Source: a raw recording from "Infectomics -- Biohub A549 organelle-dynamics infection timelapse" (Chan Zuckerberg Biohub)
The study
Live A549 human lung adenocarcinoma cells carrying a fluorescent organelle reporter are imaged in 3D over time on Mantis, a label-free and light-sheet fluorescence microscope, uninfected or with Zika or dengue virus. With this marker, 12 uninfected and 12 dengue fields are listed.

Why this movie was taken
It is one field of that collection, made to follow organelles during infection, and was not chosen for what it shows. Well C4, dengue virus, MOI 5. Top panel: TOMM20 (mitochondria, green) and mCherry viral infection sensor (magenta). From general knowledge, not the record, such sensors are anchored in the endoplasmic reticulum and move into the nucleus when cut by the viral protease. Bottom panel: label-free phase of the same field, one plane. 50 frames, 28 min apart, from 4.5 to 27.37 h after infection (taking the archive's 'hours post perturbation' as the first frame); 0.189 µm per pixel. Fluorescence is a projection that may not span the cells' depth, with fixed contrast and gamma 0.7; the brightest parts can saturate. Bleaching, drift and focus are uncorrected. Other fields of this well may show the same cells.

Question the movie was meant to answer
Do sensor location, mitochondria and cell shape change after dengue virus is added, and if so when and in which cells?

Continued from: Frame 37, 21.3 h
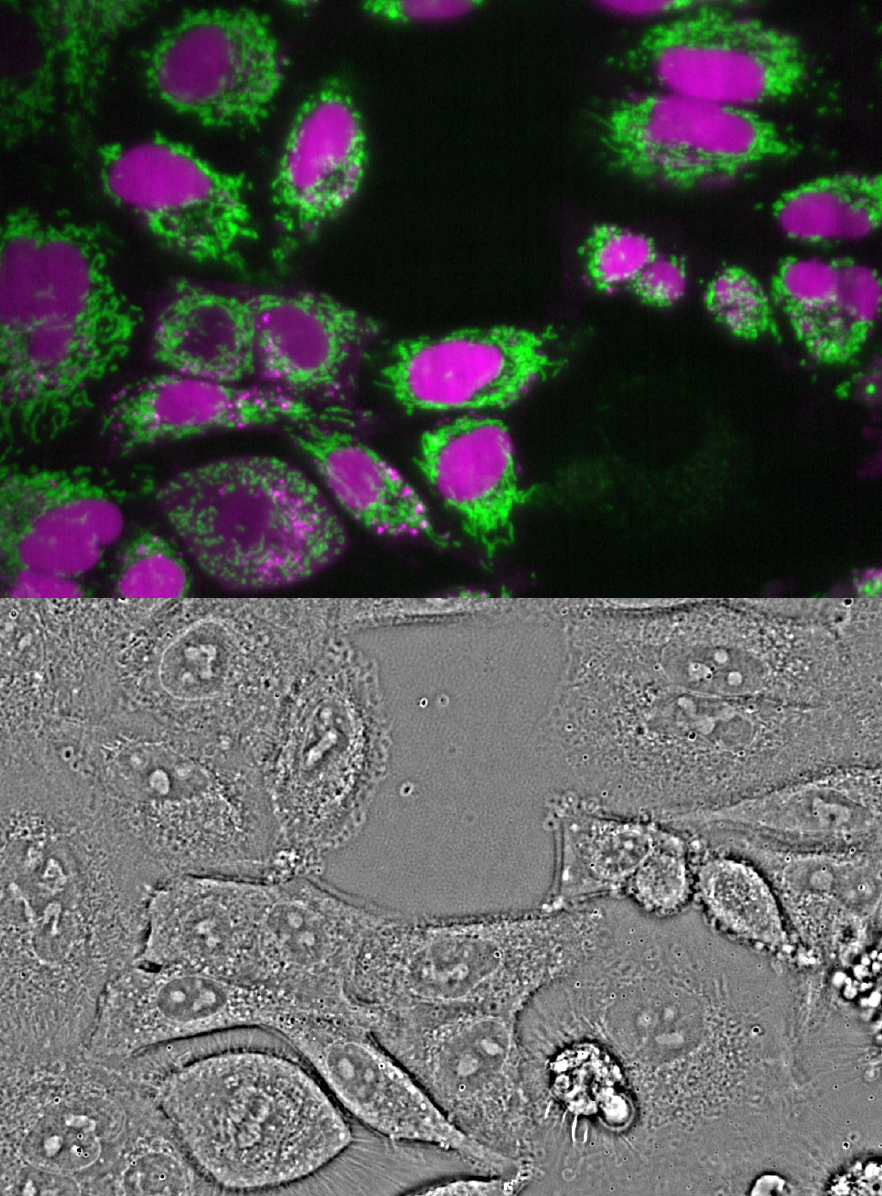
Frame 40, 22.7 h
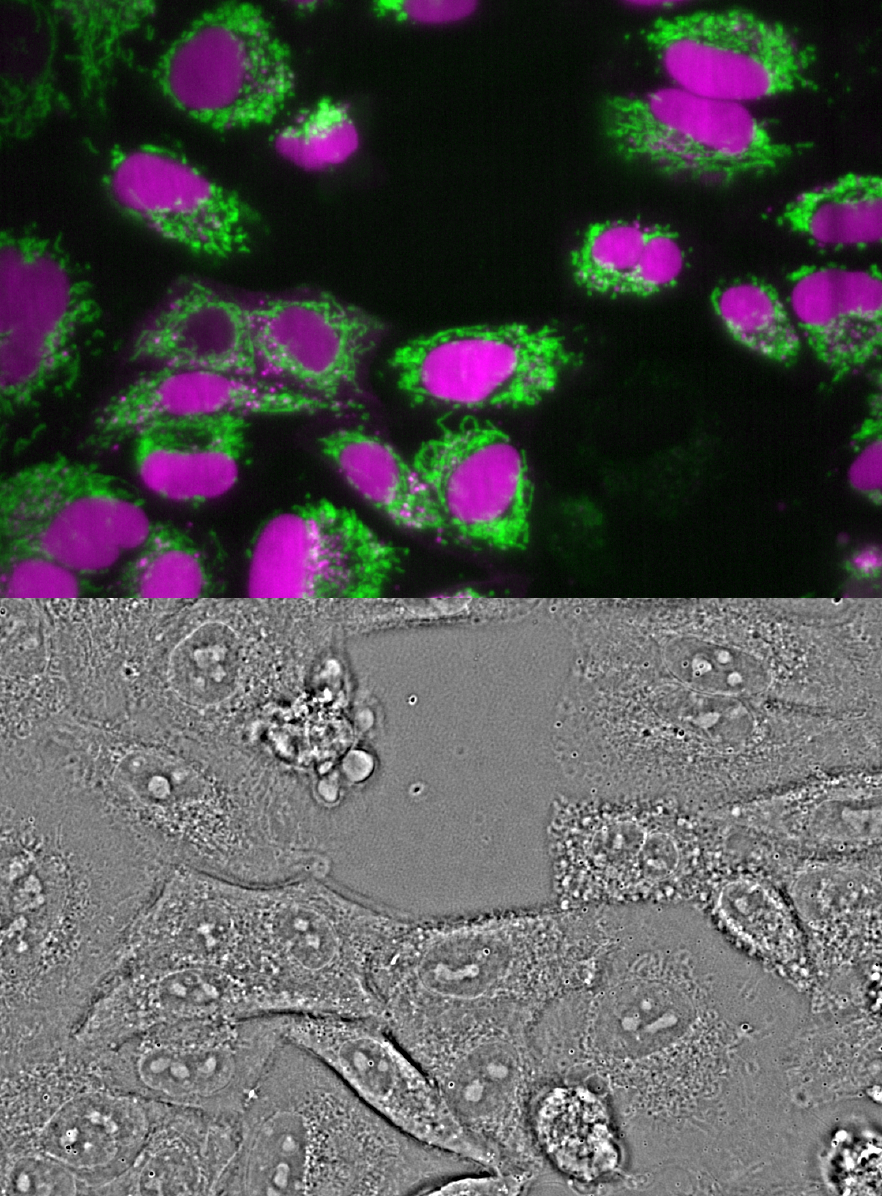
Release of the sensor is followed by different fates: one cell dies abruptly while another divides normally. The bright-nucleus cell at the gap's left edge still spreads a lamella at 22.2 h, but by 22.7 h has collapsed into a blebbing body, its mitochondria packed into a cap beside a smaller nucleus. This suggests apoptosis, and mitochondrial clumping came with the collapse rather than as a gradual prelude. The mCherry stays nuclear, so the nucleus still retains it. Dengue is a plausible cause, not a proven one.

The large lower-left cell completes mitosis by 21.8 h. Both daughters reload mCherry and regrow mitochondrial threads, while most sensor puncta pass to the lower one.

Two of the three products of the probable tripolar division now share one outline containing two nuclei, so their furrow probably regressed; I was premature in calling them three cells. The third now has a bright nucleus too. The dimmest elongated daughter barely changes.

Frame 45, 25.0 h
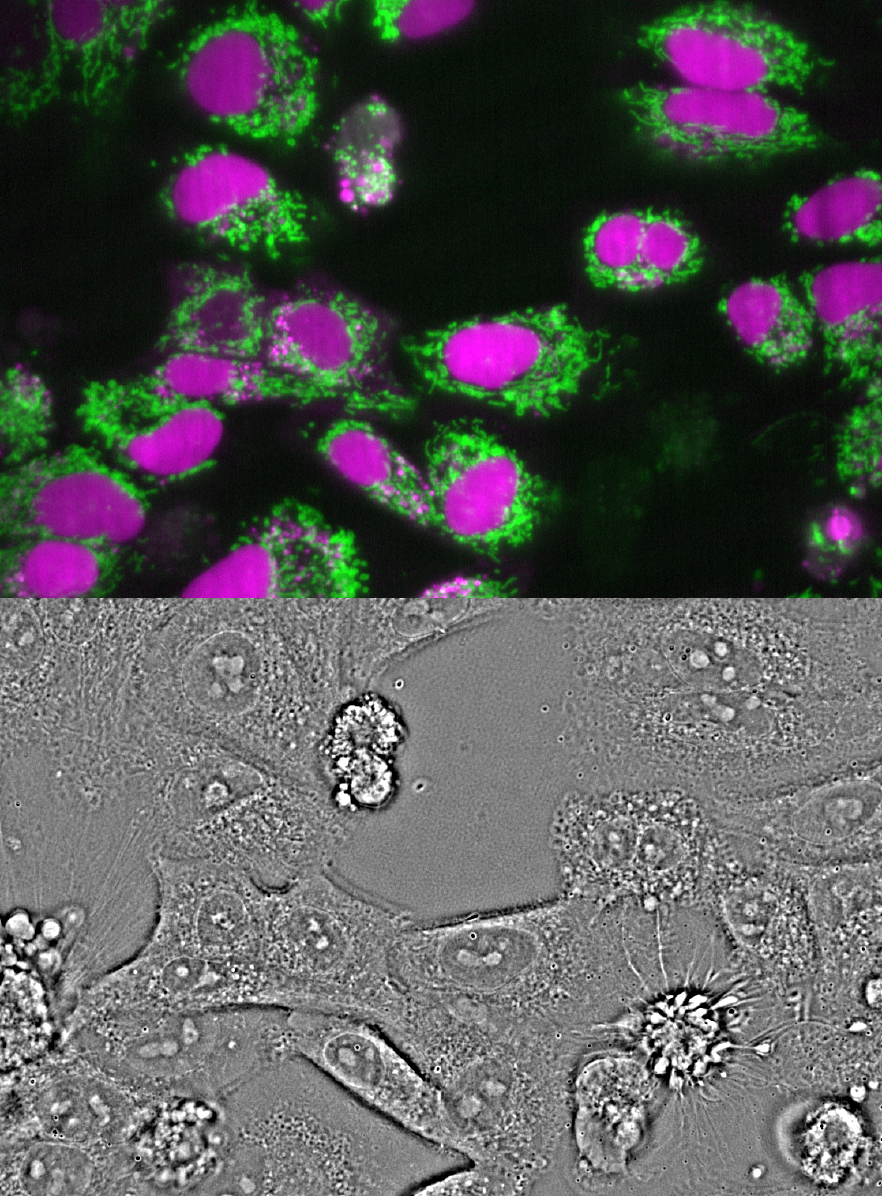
Cell death now spreads: three more spread cells collapse into blebbing bodies within about two hours, each within a frame or two, consistent with apoptosis. The second barely expressing cell goes by 23.6 h, leaving retraction fibres; its infection status is unreadable. A small bright-nucleus cell near the bottom edge follows by 24.1 h, and the large left-edge cell by 25.0 h. That large cell kept a smooth nucleus and threadlike mitochondria until 24.6 h, so in this case too clumping accompanies collapse rather than preceding it.

The cell dying at the gap's left edge loses its compact mCherry nucleus by 23.2 h. The sensor first gathers in round bodies, probably nuclear fragments or blebs, then dims and disperses while TOMM20 breaks into dots. Nuclear retention at 22.7 h was therefore brief, and a dim nucleus in a corpse does not mean absent protease.

The dimmest elongated daughter stays dark-nucleated, and surviving bright-nucleus neighbours keep extended mitochondria. Uninfected fields imaged the same way show no such wave of collapse, only one blebbing body at the edge of one field, so culture stress or phototoxicity alone is an unlikely cause. Late dengue damage is the likelier one, though no viral or caspase marker shows it directly.

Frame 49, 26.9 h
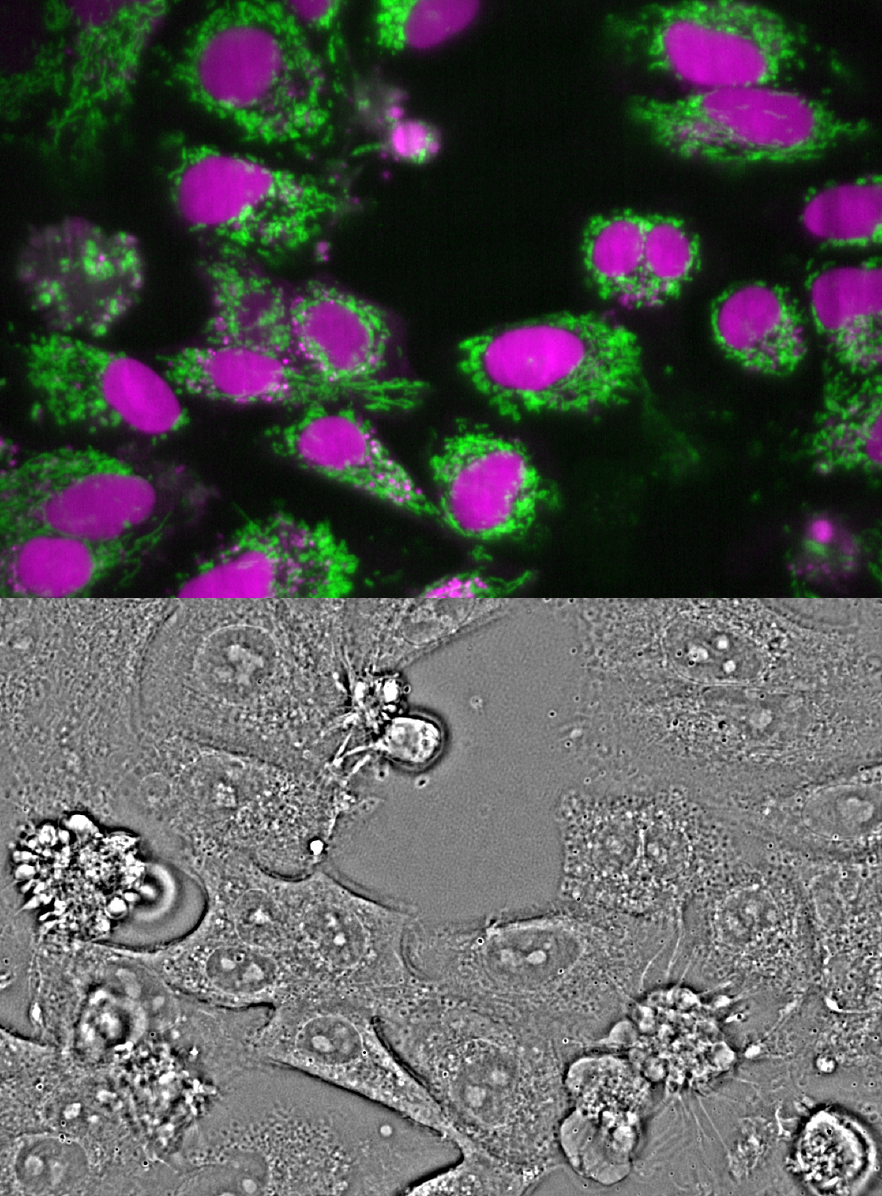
No further spread cell clearly collapses in this interval; instead the existing corpses break down while most sensor-releasing cells stay attached with smooth nuclei. The left-edge dying cell moves farther into view as a blebbing mass, in three lobes at 26.4 h, and becomes more compact by 26.9 h. Its TOMM20 is in dots and clumps and its mCherry is diffuse with no nucleus, consistent with mitochondrial fragmentation and lost nuclear containment during late apoptosis. From 25.5 h a refractile round body also lies over a lower-left daughter, but that cell keeps its bright, smooth nucleus and mitochondria beneath it, so this is probably a detached corpse or fragment rather than another death.

The corpse at the gap's left edge pulls apart: by 26.4 h a smooth, round, mCherry-bright body separates from a spiky remnant still tethered by strands, probably an apoptotic body holding nuclear material. Its bright mCherry shows that my earlier "dims and disperses" was incomplete; some sensor stayed concentrated or lay outside the imaged depth.

The dimmest elongated daughter still has a dark nucleus, while a spindle-shaped neighbour keeps long, parallel mitochondria. Below the gap, mitochondria in two bright-nucleus cells look shorter and more granular, perhaps early fragmentation, though cell thickness or focus could produce this.

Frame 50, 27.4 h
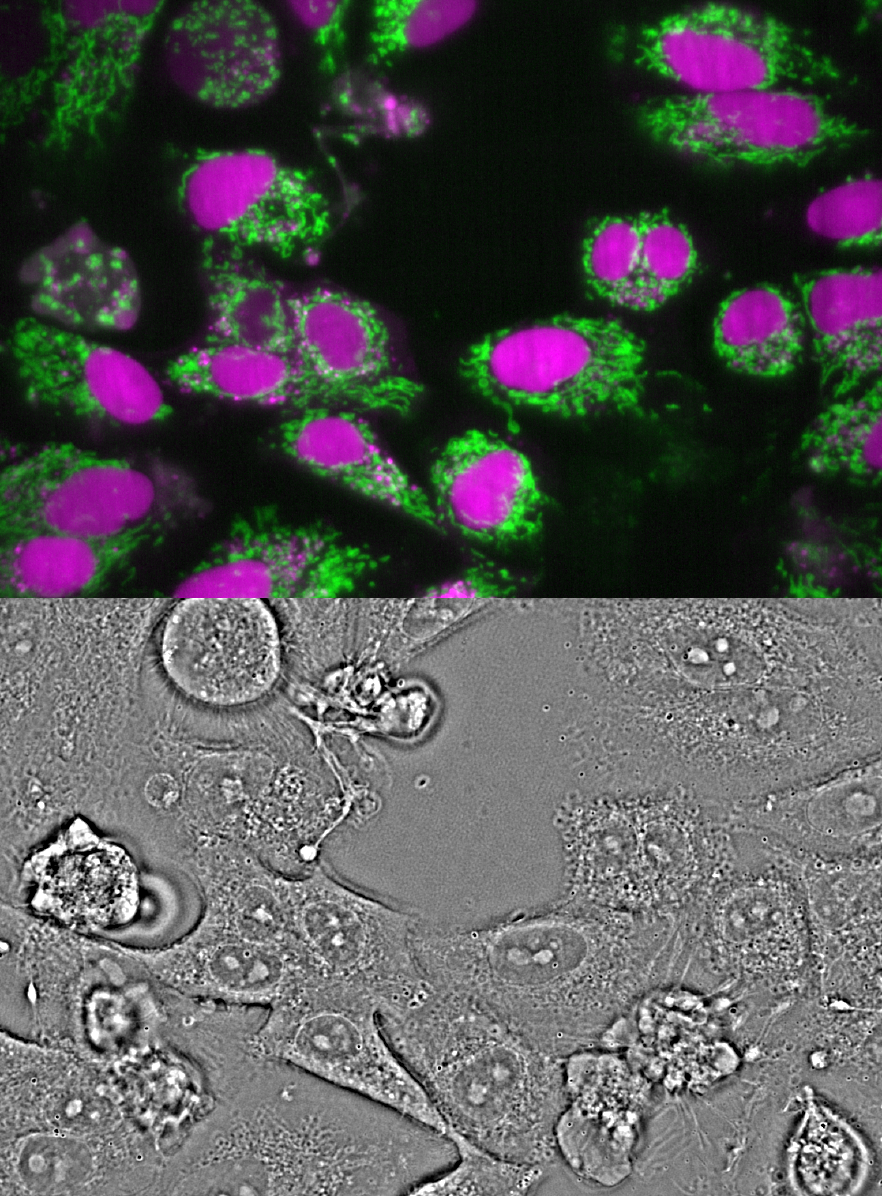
A cell with released sensor still appears able to enter mitosis at the end of the movie. The bright-nucleus cell at the upper left, spread at 26.9 h, is now smooth and round with fine retraction fibres. Its mCherry has largely left the nucleus and its mitochondria are scattered as dots, as in earlier divisions. Without a resolved chromosome plate or later frames, its outcome is unknown.

The left-edge corpse swaps many small blebs for fewer, broad ones filled with dim mCherry, while TOMM20 sits in rounded dots, consistent with late apoptotic breakdown. The body beside the gap loses its compact mCherry, leaving an irregular remnant on strands.

The dimmest elongated daughter's nucleus is better outlined as mitochondria clear it. It only about matches its cytoplasm, where its neighbours' nuclei are about three times as bright as theirs, so any cleavage is weak. Mitochondria below the gap show no clear further fragmentation. Sensor release therefore precedes many deaths here but predicts neither death nor mitochondrial collapse by 27.4 h. Uninfected cells at this time still keep nuclei at roughly a third of their cytoplasm, so the release belongs with infection; the link from release to death is only in timing.

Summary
Dengue makes its NS2B-NS3 protease at the ER, and in these A549 cells cleavage of an ER-anchored sensor would free mCherry for nuclear import. At 4.5 h the sensor was mainly cytoplasmic, with a faint nuclear haze like that of uninfected cells. From about 8.2 h nuclear mCherry rose cell by cell, close to the 8 h onset reported for a similar dengue reporter [PMC9640912]. By 12.0 h, 11 of 14 measured nuclei outshone their cytoplasm, and most kept brightening until about 14 h. An elongated lineage stayed dark until about 16-19 h, and one of its daughters was still dim at 27.4 h. Cells with released sensor kept dividing: mitosis dispersed mCherry, and the daughters reloaded it within about a frame or two.

TOMM20-labelled mitochondria scattered temporarily in mitosis but otherwise stayed largely threadlike. Between about 20.4 and 25.0 h seven cells collapsed into blebbing bodies, consistent with apoptosis. Five had nuclear sensor; two expressed too little reporter to read. Mitochondria clumped or broke into dots during or after collapse. Many bright-nucleus cells were still attached at 27.4 h.

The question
The movie, compared with uninfected fields, answers most of this. Sensor location clearly changes: compare mostly dark or hazy nuclei at 4.5 h with filled nuclei at 12.0 h, while the elongated cells lag until about 19.4 h. Uninfected nuclei stay near a third of their cytoplasm to 27.4 h, even after division, so leaky cleavage or rising expression is an unlikely cause. Cell shape changes late and only in some cells, with blebbing deaths visible at 22.7 and 27.4 h. Three uninfected fields show no such wave, only one blebbing body at a field edge, which argues against culture stress or phototoxicity alone. Mitochondria show no consistent change before death, and thread length does not shorten relative to uninfected fields. Dengue protease can cut mitofusins and impair fusion in A549 cells by 24 h [PMC4696832], but thread length does not measure fusion. Limits remain: the controls come from one other well, there is no viral stain, and nuclear sensor did not predict death by 27.4 h. One field from an infected well lacking the sensor also showed little death, though its infection cannot be read.

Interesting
1. The elongated lineage contained cytoplasmic sensor but released it about nine hours late, and sister cells differed. This could mean later infection, slower replication or stronger antiviral defence. The delay is clear; its cause is unknown. Lineage tracking followed by staining for viral RNA, NS3 and interferon-induced proteins would separate these.

2. The gap-edge cell dispersed its sensor at 19.9 h and had split three ways by 20.8 h, then two products merged into a binucleate cell that persisted to 27.4 h. Extra centrosomes and a failed furrow are likely, but this is one event in a cancer line. Centrosome and chromatin labels, with error rates compared between infected and uninfected fields, would test any viral contribution.

3. The large left-edge cell kept threadlike mitochondria until 24.6 h and had collapsed by 25.0 h. Death may therefore be a rapid switch rather than gradual mitochondrial failure, though function was not measured and 28-min sampling could miss steps. Faster imaging with membrane-potential and caspase reporters, with and without a caspase inhibitor, would test this.

